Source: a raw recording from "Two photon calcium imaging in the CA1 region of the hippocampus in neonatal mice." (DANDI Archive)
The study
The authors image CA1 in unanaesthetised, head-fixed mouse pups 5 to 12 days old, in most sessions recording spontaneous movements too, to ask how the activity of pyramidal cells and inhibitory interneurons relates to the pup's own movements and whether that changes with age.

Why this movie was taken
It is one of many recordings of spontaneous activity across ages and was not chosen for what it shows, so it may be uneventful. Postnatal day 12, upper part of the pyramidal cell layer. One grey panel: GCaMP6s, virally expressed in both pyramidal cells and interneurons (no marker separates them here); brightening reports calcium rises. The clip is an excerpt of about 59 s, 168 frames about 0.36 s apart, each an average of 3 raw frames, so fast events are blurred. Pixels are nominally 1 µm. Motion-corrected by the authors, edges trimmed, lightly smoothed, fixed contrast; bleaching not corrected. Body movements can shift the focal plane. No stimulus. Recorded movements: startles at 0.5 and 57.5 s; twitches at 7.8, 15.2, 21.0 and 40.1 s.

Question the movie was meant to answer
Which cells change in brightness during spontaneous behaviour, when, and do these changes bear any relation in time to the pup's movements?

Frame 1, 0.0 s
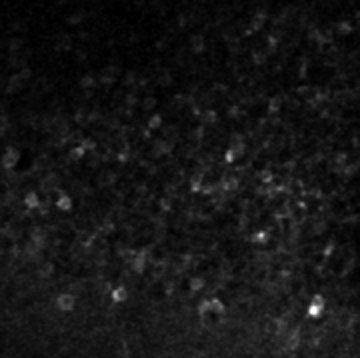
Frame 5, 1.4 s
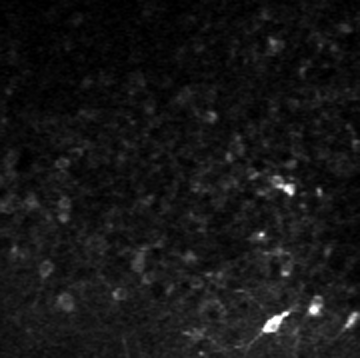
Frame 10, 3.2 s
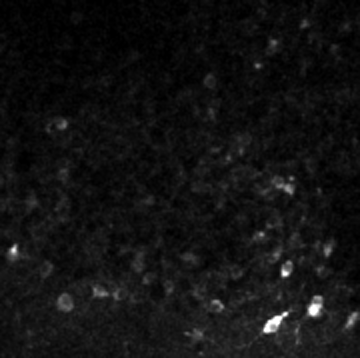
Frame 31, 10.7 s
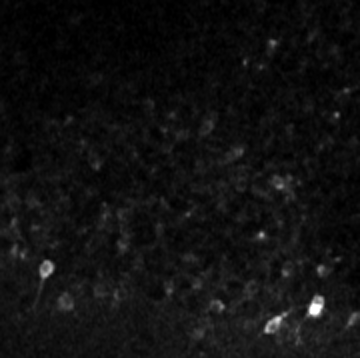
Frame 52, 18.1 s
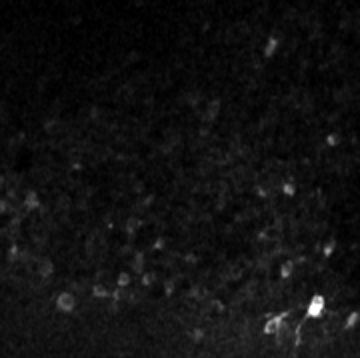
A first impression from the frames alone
One probable interneuron brightens within a second of all six movements, while the layer does not. Seen: the spindle cell starts to rise after the startles at 0.5 and 57.5 s and after the twitches at 7.8, 15.2, 21.0 and 40.1 s. It also rises near 24.2, 26.3, 32.7 and 51.9 s without a recorded movement. The 7.8 and 21.0 s rises are the cleanest, because the soma was already a sharp, dim outline in place and no layer burst was under way. Known: movement feedback to CA1 weakens toward the second postnatal week. Inference: a residual link may persist in selected cells at P12, through sensory feedback, arousal or shared network input. The cell was picked out after the fact from hundreds, so chance matching is more likely than the raw coincidence suggests.

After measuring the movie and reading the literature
A likely inhibitory neuron answers every recorded movement
In a one-minute clip from a 12-day-old mouse pup, one spindle-shaped hippocampal cell, probably an inhibitory neuron, lit up within about half a second of all six recorded movements, and also four times without one, which fits what the source paper already reports for inhibitory neurons as a group.

What cannot be tested here comes first: the whole recording, the raw frame rate, the authors' cell labels and the movement video were not available, so neither the identity of the cell nor what drives it is shown.

What is seen is simple. A spindle-shaped cell with fine processes lies at the lower margin of the CA1 pyramidal layer of a 12-day-old pup. It rises after 6 of 6 scored movements, by 580 to 1242 units, with the first brighter frame 0.1 to 0.45 s later. It also rises 4 times without a scored movement, so 6 of its 10 large rises are at movements.

The cell is often active and was picked after the fact. On rise size, no other of 168 circular alignments matches the real one; on the plain 6/6 count, 4 of 168 do. Using only the four interior movements and shifts without wrap, the real alignment is first of 71. Corrected for choosing among 220 spots, it ranks second of 168. Chance is unlikely but not excluded.

The raw data handling is an unlikely source. Averaging three raw frames blurs timing to 0.36 s and cannot create rises of this size at movements, although it hides whether the cell leads or lags within that time. The fixed display range clips peaks, not onsets. There is no projection in depth. Residual shift is at most 0.4 px, and the outline is in place before the rises at 7.8 and 21.0 s. The excerpt limits the count to six movements.

The cell is not alone. The right-edge spindle cell follows 5 of 6 movements (p 0.006), the patched cell only 3 of 6 (p 0.054). When bright cells were chosen blind to their response, they followed movements in this clip (p 0.018) and in the same pup's lower plane (p 0.006), but not in another P12 pup (p 0.226). The layer mean does not rise; its fall after movement is not significant in this clip (p 0.45).

The first reader called this a possible residual of a weakening link. The source paper (PMC9363116) reports instead that pyramidal cells are inhibited or detached after P9 while interneurons stay movement-activated, from 3.9% to 10% active at P10-12. This cell fits that, if it is an interneuron, which its shape only suggests.

Two rises without scored movement come as layer bursts end, at 32.4 and 51.5 s. Unscored movements or local recruitment could explain them; the test over all onsets gives p 0.064, and the paper already discusses undetected movements and recurrent inhibition. Nothing new is left beyond a clear single-cell illustration.

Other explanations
1. Chance match of an often-active cell picked after the fact: about 8%. For: 10 large rises in 59 s, 4 of 168 alignments also reach 6/6, 4 of 167 shifts give some 6/6 maximum. Against: size test at its floor, corrected rank 2 of 168, interior non-wrapped test first of 71.
2. Focus or brain motion: about 3%. For: row distortion after the 0.5 s startle (frames 5-6). Against: shift <=0.4 px, outline in place at 7.8 and 21.0 s, decay over seconds, steady surround. Small z shifts cannot be measured.
3. Local network state (end of a layer burst) as sole cause: about 9%; plausible as an added drive. For: rises at 32.4 and 51.5 s as the layer falls; r -0.32 with layer slope (uncorrected p 0.006, lag chosen from several). Against: rises at 7.8, 21.0 and 57.5 s without a burst; layer fall after all spindle onsets p 0.064.

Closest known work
PMC9363116 (opened; source paper, the nearest known): same age, method and effect, as group averages with surrogate tests. Left over: only that this one cell follows 6 of 6 movements in one clip, an illustration and not a new result.
PMC7438055 (not opened): DeepCINAC, the authors' event-inference toolbox; could label this cell.
PMC6428725 (not opened): calcium in CA1 interneuron dendrites during locomotion in awake mice; not pups or twitches.
PMC10808551 (not opened): parvalbumin interneurons rise with running speed in mice exploring virtual environments.
PMC10217913 (not opened): somatosensory stimulation evokes early sharp waves in neonatal rats; a possible feedback route, not interneuron-specific.

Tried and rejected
- Bright cells as a movement-following class in the other pup: not supported (p 0.226). In the lower plane it holds (p 0.006), but ordinary spots also pass (0.018).
- Patched cell as a third follower: 3 of 6, p 0.054.
- Missed movements at 32.4 and 51.5 s from image motion: shifts and row roughness too small to decide.
- Layer lowered by movement: main p 0.45, lower plane 0.019, other pup 0.083, P6 0.17.
- Layer high before movement: other pup p 0.006, main 0.47, lower plane 0.064.
- Layer fall after spindle onsets: p 0.064.
- The -0.34 s latency at 7.8 s in a check is an error of my threshold rule on a falling baseline; the rise starts at 8.2 s.
- Sizes of the four unscored rises in a check came from misaligned frames; a check is used.
- Whole-session averages, raw frame rate, cell labels and movement video: not available.

